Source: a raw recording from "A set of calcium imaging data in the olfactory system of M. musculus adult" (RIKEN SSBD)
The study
In vivo two-photon imaging of sensory neurons, their axon terminals in olfactory bulb glomeruli, and mitral/tufted cells, comparing activity during nasal airflow and during odors at several dilutions.

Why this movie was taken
One of a series of odor trials. A tracheotomized living mouse gets artificial sniffing (one cycle per 0.6 s, inferred) and ethyl hexanoate 1:100 (inferred from the file label) for 12 s. Stimulus times were not recorded; onset near 55 s is inferred from other trials of the series, so the end would be near 67 s. GCaMP3 (brighter when calcium rises) is in mitral/tufted cells, inferred to be dendrites in glomeruli. Both panels show the same 453 x 24 µm strip, 0.66 µm per displayed pixel. Top: fluorescence in gray. Bottom: dF/F against the 48-53 s mean: black no change, red +30%, yellow +80%, white +150% or more, blue -25%, cyan -50%. Frames are 0.103 s apart, each the mean of 3 scans, from 48.0 to 75.8 s of an 81 s recording. The map is blurred by 4 µm; detector offset, motion and bleaching are uncorrected.

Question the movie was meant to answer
Does mitral/tufted calcium change around the odor exposure, and if so where, when and in which direction?

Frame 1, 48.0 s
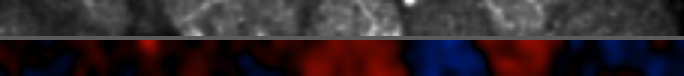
Mitral and tufted cells, the output neurons of the olfactory bulb, send apical dendrites into glomeruli, where they branch into tufts. The strip probably crosses several of these: GCaMP3 outlines rounded patches of fine neuropil, some with brighter dendrite-like strands, separated by darker gaps. From other work, each glomerulus collects axons from sensory neurons expressing one receptor type. Their glutamate excites the tufts, so calcium enters through NMDA receptors and voltage-gated channels, while periglomerular and granule cells provide inhibition. Many sensory neurons also respond to airflow pressure, so sniffing alone can drive glomeruli at the sniff rhythm. Ethyl hexanoate should add excitation in glomeruli whose receptors bind it, and inhibition may quiet others.

This frame precedes the inferred odor onset by about 7 s, yet the network is not uniform. Calcium is modestly above its local mean, by less than about 30%, in two brightly labelled glomeruli, and slightly below it in the dimmer territory between them; elsewhere it lies near the mean. The changes fill whole patches and switch sign near their borders, as expected if the tufts within a glomerulus share input. Neighbours are probably at different phases of airflow-driven activity, but spontaneous fluctuation or slow drift could look the same in one frame.

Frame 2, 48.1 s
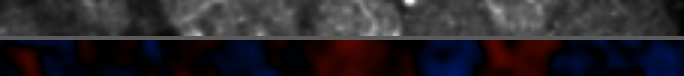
The mitral/tufted tufts keep the same pattern of signs over this tenth of a second, about one sixth of a sniff cycle, but at roughly half the size. Calcium is still slightly raised in the two brightly labelled glomeruli and slightly low in the dimmer territory between them. Because the pattern recurs in separately scanned frames, pixel noise alone is an unlikely cause, though sniff-driven activity and slow drift both remain possible.

The rise has weakened in both bright glomeruli, from about +12% to +5-6%, and the larger one's flank nearest the dim territory is almost back to its mean. Calcium clearance after an inhalation-driven input could begin this way, but GCaMP3 typically decays over hundreds of milliseconds, so one small step cannot establish it. The uneven fading at that flank also qualifies the earlier whole-patch description: tufts of different cells may differ within a glomerulus, or slight tissue motion may have shifted the bright strands there. Elsewhere, the weak changes look like baseline flicker.

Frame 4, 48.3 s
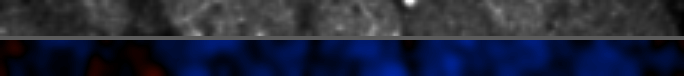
Mitral and tufted cells across most of the strip have moved into a low-calcium phase. The two brightly labelled glomeruli passed from modestly above their mean, through about the mean, to slightly below it in roughly 0.2 s, a third of a sniff cycle. The dim territory between them was already low and stayed low, so the glomeruli now largely share one sign; the few weakly positive patches lie near the dark gap toward one end, where low baseline fluorescence makes dF/F noisy.

This speed makes slow drift a poor explanation for the earlier rise. Probably airflow-driven glutamate release has paused, letting pumps and exchangers clear calcium from the tufts, perhaps helped by periglomerular inhibition. The larger fall in the bright glomeruli suggests stronger rhythmic drive there. A small shift in depth could also dim many tufts together; recovery at about 0.6 s intervals would favour sniffing, though motion locked to that rhythm could mimic it.

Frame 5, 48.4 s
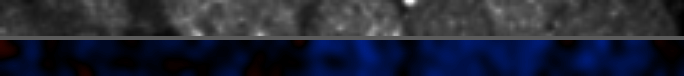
Mitral and tufted tufts are no longer moving together. In the large bright glomerulus beside the broad dark gap, calcium has returned from slightly below its mean to about the mean. Its neighbour across a narrow gap, which carries bright dendrite-like strands, remains low, as does most of the territory beyond it. The transition lies close to the gap between the two glomeruli, which supports separate glomerular inputs and makes a uniform depth shift less likely, though uneven tissue motion could still contribute.

The large glomerulus probably receives airflow-driven glutamate earlier in the sniff cycle, while its neighbour is still clearing calcium or is held down longer by local inhibition. From other work, glomeruli differ in their phase relative to sniffing. The recovery is weak, however, and only brings the tufts back to baseline, so the next frames must show whether calcium climbs above the mean near 48.6 s, one cycle after the first elevated frame.

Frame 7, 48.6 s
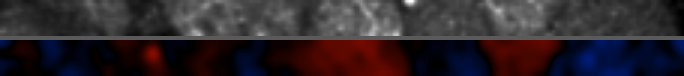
Mitral and tufted tufts in two glomeruli have entered a new calcium rise, about 0.6 s after the first elevated frame and well before the inferred odor onset. The strand-bearing glomerulus and the bright one beyond the dim territory crossed from below to above their means within 0.1 s, then reached about +10%. The dim territory between them stayed slightly low, restoring the pattern seen at 48.0 s.

This recurrence favours airflow-driven glutamate release onto the tufts each sniff, with fast calcium entry and selective glomerular recruitment. One interval cannot prove rhythm, and the strands also look sharper, so a slight focus shift may add to the rise. Tracheotomy separates breathing from nasal airflow, but breathing could still move the brain.

The large glomerulus beside the broad gap also moved, but less: it recovered from about -6% to +1% and had levelled off before the other two finished rising. This fits a weaker airflow drive arriving slightly earlier in the sniff, although a change this small needs repeated cycles to confirm.

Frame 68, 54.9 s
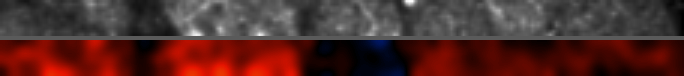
Mitral and tufted tufts in the large glomerulus beside the broad gap have abruptly begun a strong calcium rise, as have those in the dim neuropil across that gap. Both went from about baseline to roughly +20% within 0.1 s, close to the inferred odor onset. The rise stops at the narrow gap: the strand-bearing neighbour is at about its mean. That sharp border argues against tissue motion and fits receptor-specific input, probably ethyl hexanoate driving synchronous glutamate release and spiking. Persistence must still be shown.

Since 48.6 s the strand-bearing glomerulus and the bright one beyond the dim territory have pulsed together by about 9% either side of their means every 0.60 s, last near 54.6 s, so airflow probably drives them each sniff. The large glomerulus followed at about half that size, peaking about 0.05 s earlier, while the neuropil across the gap barely moved. The new response starts 0.2-0.3 s after the airflow peak, perhaps reflecting odor arrival and slower odor transduction.

The far end also pulsed with some sniffs, reaching about +18% at 54.7 s. It and the dim territory are still modestly raised, but were so before this step, so odor cannot clearly be credited there.

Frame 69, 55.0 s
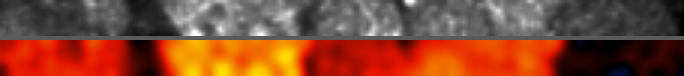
Mitral and tufted cells in most of the glomeruli sampled are now excited, strongly and with staggered onsets. The large glomerulus beside the broad gap climbed from about +20% to +60%, and the neuropil across that gap from about +17% to +30%. The strand-bearing glomerulus jumped from about its mean to +24%, and the dim territory and the bright glomerulus beyond it together reached about +40%. So the narrow gap noted at 54.9 s marked a difference in onset time, not a limit of the response, and odor now probably drives the dim territory too.

The later glomeruli are rising at a sniff phase when the airflow-driven ones were low before odor, so this is not simply their usual rhythm. Receptors with lower affinity for the ester probably reach threshold later in the inhalation, though slower network excitation could also delay them. The far end fell from slightly raised to about its mean, across a sharp border: calcium clearance or early inhibition could explain that, but one step cannot show suppression.

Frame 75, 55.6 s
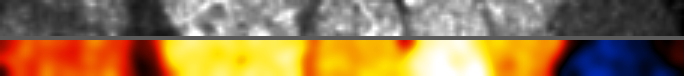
Mitral and tufted tufts now follow the odor with different dynamics, each glomerulus keeping its own timing. Calcium in the large glomerulus beside the broad gap peaked near +75%, dipped to about +50%, and rose again to about +95%. The neuropil across the gap fell almost to its mean, then returned to about +40%. Both rebounds come roughly one 0.6 s cycle after their 54.9 s onset, so each sniff probably delivers a fresh pulse of glutamate.

The strand-bearing glomerulus peaked about 0.2 s later and dipped only partly. The dim territory climbed to about +130%, held there through the dip seen elsewhere, and then rose further, while the bright glomerulus beyond it dipped and recovered; they should no longer be treated as rising together. Prolonged receptor input or dendritic depolarization could bridge sniffs there.

The far end sank to about 10% below its mean without rebounding, and the sniff pulses it showed before odor are gone. This strengthens the case for suppression. Periglomerular or short-axon cells may be reducing its activity, or the odor may be lowering its sensory input. Its stable texture and sharp border make tissue motion less likely.

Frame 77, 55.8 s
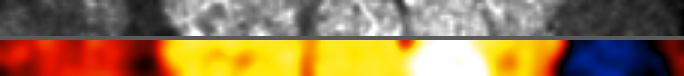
Mitral and tufted tufts repeat their staggered timing in the second odor sniff. The large glomerulus and the neuropil across the broad gap are already clearing calcium, easing from nearly +100% to +80% and from about +40% to +28%. Meanwhile the strand-bearing glomerulus climbs from about +70% to +85%. It again trails the large one by about 0.2 s, so the lag probably belongs to its input, through receptor affinity or odor access, rather than to a one-time delay in odor arrival. Slower local excitation remains possible.

The bright glomerulus beyond the dim territory peaks near +75% about 0.1 s before the strand-bearing one and is already falling. These two pulsed together under airflow alone, so odor has pulled their sniff phases apart. Probably their receptors differ in sensitivity to the ester.

The dim territory reaches +150% or more at its centre, where the map's ceiling hides the height of its peak. The far end stays about 10% low while its neighbour rises, consistent with sustained inhibition that bridges sniffs, although reduced sensory drive could look the same.

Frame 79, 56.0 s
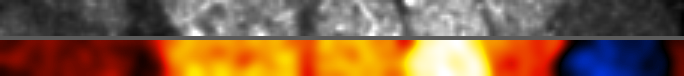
Mitral and tufted tufts in all the excited glomeruli are now clearing calcium between odor sniffs, in the order they were recruited. The large glomerulus drops first, from about +80% to +63%, then nearly levels off. Its strand-bearing neighbour stays near +80% for another 0.1 s before falling to about +60%, so the lag seen on the rise also appears on the fall. The bright glomerulus beyond the dim territory falls faster, to about +38%, and the neuropil across the broad gap sinks to about +14%, still above its mean. Their strands and texture stay in place, which makes motion an unlikely cause.

Probably glutamate release has paused while pumps and exchangers extrude calcium; the different rates may reflect how long receptor input or dendritic depolarization persists. The dim territory finally slips just below the map's ceiling, so its strong response does relax, though late and slightly.

The far end stays about 10-15% low even as its neighbour declines, as slow inhibition outlasting each sniff would predict, though lost tonic drive also fits.

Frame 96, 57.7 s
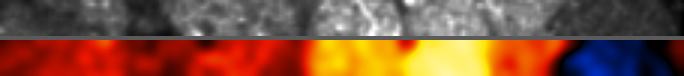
Mitral and tufted cells have moved from a shared early burst to glomerulus-specific adaptation, while each sniff still drives them. The large glomerulus, about +100% at its early peak near 56.2 s, now reaches only about +55% and falls to about +25% between sniffs. Its strand-bearing neighbour still reaches nearly +80%, peaking about 0.2 s later, so it is near its peak as the large one empties. The neuropil across the broad gap grew instead, peaking near +50%. These opposite trends argue against bleaching or fading odor supply as the sole cause. The early, strongly driven glomerulus probably loses input through sensory-neuron desensitization or presynaptic inhibition, though lateral inhibition could contribute.

The dim territory has relaxed from its early maximum to about +80-115%. Having held through the first dip of the others, it now falls and rises with each sniff, the last to peak. As its input weakens, its tufts probably have time to clear calcium between sniffs.

The far end stays about 10% low with little sniff modulation, consistent with sustained inhibition or lost tonic drive.

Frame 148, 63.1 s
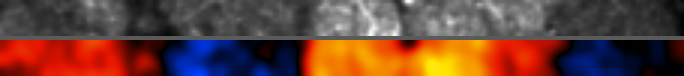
Mitral and tufted tufts in the large glomerulus have switched from excitation to suppression while their neighbours still follow each sniff. About +55% at the peak near 57.4 s, they lost height with every sniff and sank through their mean between about 59 and 60 s. They are now 5-10% low on average through a full 0.6 s cycle, with only a trace of rhythm. The loss is deepest, 10-20%, in the half away from the strand-bearing neighbour; the nearer half lies close to baseline. The neuropil across the broad gap still swings from about +20% to +50%, so odor is evidently still arriving and global bleaching cannot explain the loss.

The first and strongly recruited glomerulus has thus almost stopped responding. Its high-affinity sensory neurons may have desensitized or entered depolarization block; in other work, mouse receptor neurons lacking a cAMP buffer burst and then fall silent during sustained depolarization (PMC7198493). A fall below baseline suggests added inhibition or lost tonic drive; calcium here cannot separate these.

The strand-bearing glomerulus and dim territory adapt only partly, peaking near +57% and +65-70%, with the staggered order preserved. The far end remains suppressed.

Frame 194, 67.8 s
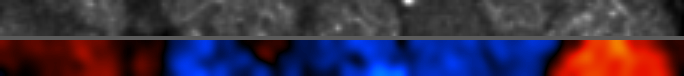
Mitral and tufted tufts have lost their odor-driven pulses, and the far-end glomerulus, suppressed throughout the odor, has turned strongly active. From about 67 s the strand-bearing glomerulus, the dim territory and the bright one beyond stopped pulsing, crossed their means near 67.2 s, and slid to about 15% below within one sniff cycle. The strand-bearing one does not even show the airflow pulse it had before odor. The neuropil across the broad gap stays only weakly raised, with little rhythm. This fits the odor ending near 67 s, as inferred. Inhibition outlasting the odor, or depressed sensory input, probably explains the undershoot.

The far end rose to about +8% at 67.2 s, eased to its mean, then climbed to about +35%, more in places, over 0.3 s. The two rises are one 0.6 s sniff apart and fall at the phase of its airflow pulses before odor, so airflow probably paces them. Its strands brighten in place and the rise stops at its border, so motion is unlikely. Released lateral inhibition, perhaps adding rebound spiking to an airflow-driven sniff, is my best guess. Sensory neurons recovering from suppression or depolarization block as odor thins could do the same.

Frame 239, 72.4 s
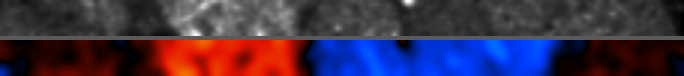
Mitral and tufted tufts in the large glomerulus have gone from suppression to renewed excitation, about 5 s after the inferred odor end. From about 70.5 s it recovered in steps, each sniff giving a larger pulse: about +6%, +15%, +26% and now over +30%, rising from about +12% within the sniff. Airflow alone moved this glomerulus only about 5% either side of its mean before odor, so simple recovery does not explain the activity. Probably its sensory neurons, recruited first at odor onset, recovered from desensitization or depolarization block and now respond to thinning residual odor. The new pulses peak about 0.1 s earlier in the sniff than its airflow pulses did, close to its odor phase, as this predicts. Released inhibition could contribute.

The far end's surge faded over the following sniffs to pulses of about +10%, similar to those before odor, around a mean only slightly raised. It has probably regained its ordinary airflow drive. The strand-bearing glomerulus, dim territory and bright one beyond remain about 20-25% low, the first and last with weak pulses. Lateral inhibition or depressed airflow input could hold them there; the far end's return argues against uniform bleaching alone. The neuropil across the broad gap is only slightly raised.

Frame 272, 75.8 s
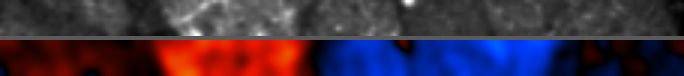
Mitral and tufted tufts in the large glomerulus are now responding more strongly to each sniff, although the inferred odor end was more than 8 s ago. Calcium there jumps from about +32% to +54% within 0.2 s, then falls back to about +30% by 75.8 s. Both the peaks and the level between sniffs have risen steadily since 72.4 s. Strands brighten and fade in place, favouring calcium over motion. Thinning odor alone should give shrinking pulses, so recovery of sensory-neuron responsiveness or release from inhibition probably outpaces any odor loss.

The strand-bearing glomerulus has regained a clearer rhythm from a depressed floor: it lifts from about -20% to -5%, peaking roughly 0.1 s after its neighbour, then sinks again. Sniff-driven input evidently reaches its tufts, whether airflow or residual odor, while inhibition or weakened tonic drive may keep calcium low. The dim territory and the bright one beyond stay 15-25% low with only faint modulation; bleaching may add to this. The far end stays near its mean, with small sniff pulses, and the neuropil across the broad gap slightly raised, so recovery remains glomerulus-specific and incomplete.

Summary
Mitral and tufted cells gather sensory input in glomerular tufts, where GCaMP3 reports calcium entering during excitation. Before odor, tufts in the strand-bearing glomerulus and the bright one beyond the dim territory pulsed together by about 9% either side of their means every 0.60 s, probably from airflow-driven glutamate release each sniff. The large glomerulus followed at half that size, and the far end pulsed irregularly. From 54.9 s most glomeruli were strongly excited, with staggered onsets. The large glomerulus led and its strand-bearing neighbour trailed by about 0.2 s, while the dim territory reached at least +150% at its centre. The far end fell about 10% and lost its sniff pulses.

Adaptation then diverged. The large glomerulus peaked near +100%, fell through its mean between 59 and 60 s, and stayed low until about 70 s. The strand-bearing glomerulus, dim territory and bright one beyond weakened only partly, and the neuropil across the broad gap kept pulsing to about +50% until nearly 67 s. Pulses then stopped, these three glomeruli settled about 20-25% below their means, and the far end surged to about +35% (67.8 s). From about 70.5 s the large glomerulus reactivated sniff by sniff, reaching +54%, while a weak rhythm returned in the strand-bearing one. Receptor affinity, desensitization and local inhibition probably shape these differences, but calcium alone cannot separate them.

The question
Yes, calcium changes around the odor exposure, and in both directions. Tufts in most of the strip rise at 54.9-55.6 s, while those at the far end fall. From about 60 s the large glomerulus is suppressed beside excited neighbours. Sniff-paced odor pulses run from about 54.9 to 67 s, matching the expected 12 s; 67-75.8 s shows the aftereffects. Three other trials of the same field repeat the onset order, the large glomerulus's loss and return, the far-end suppression and the late undershoot, so these are not accidents of one trial. The movie answers where, when and in which direction clearly. It answers only partly whether odor is the cause, because stimulus times are inferred and no blank trial was available. Slow negative shifts are least secure, since bleaching is uncorrected. Sharp borders, opposite signs and in-plane drift mostly below one displayed pixel argue against motion or bleaching as the main cause.

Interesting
1. The large glomerulus responds first, almost stops during odor, then reactivates after it. Its late pulses peak nearer its odor phase than its airflow phase, which suggests residual odor. Its sensory neurons may have high affinity and enter depolarization block, recovering as odor thins; such silencing occurs in mouse receptor neurons lacking a cAMP buffer (PMC7198493). The sequence is clear and repeats in all four trials; the mechanism is a guess. Image sensory axon terminals in the same glomerulus across dilutions: block predicts matching silence that disappears at weaker doses.

2. Odor changes when glomeruli peak within the sniff. The strand-bearing glomerulus and the bright one beyond the dim territory share a phase under airflow alone, but odor makes the bright one lead by about 0.06-0.1 s, again in all four trials. Adaptation differs too: the neuropil across the broad gap follows every odor sniff, so odor supply persists while the large glomerulus fails. I am confident of the differences, less so that they arise in receptors. Compare terminal and tuft timing while varying dose and sniff rate, with faster imaging.

3. The far end is suppressed and loses its airflow rhythm during odor, then regains the rhythm soon after, in all four trials. Its surge to about +35% occurs only in this trial; in the others it reaches no more than about +14% in the first 3 s after odor, so a strong rebound is not a regular feature. Lateral inhibition is one explanation, and odor suppressing its sensory neurons is another. Repeat trials, vary odor duration, image its terminals and locally block GABA receptors: lateral inhibition acting on the tufts predicts that terminals keep their airflow rhythm and that blockade restores the tufts' rhythm during odor.

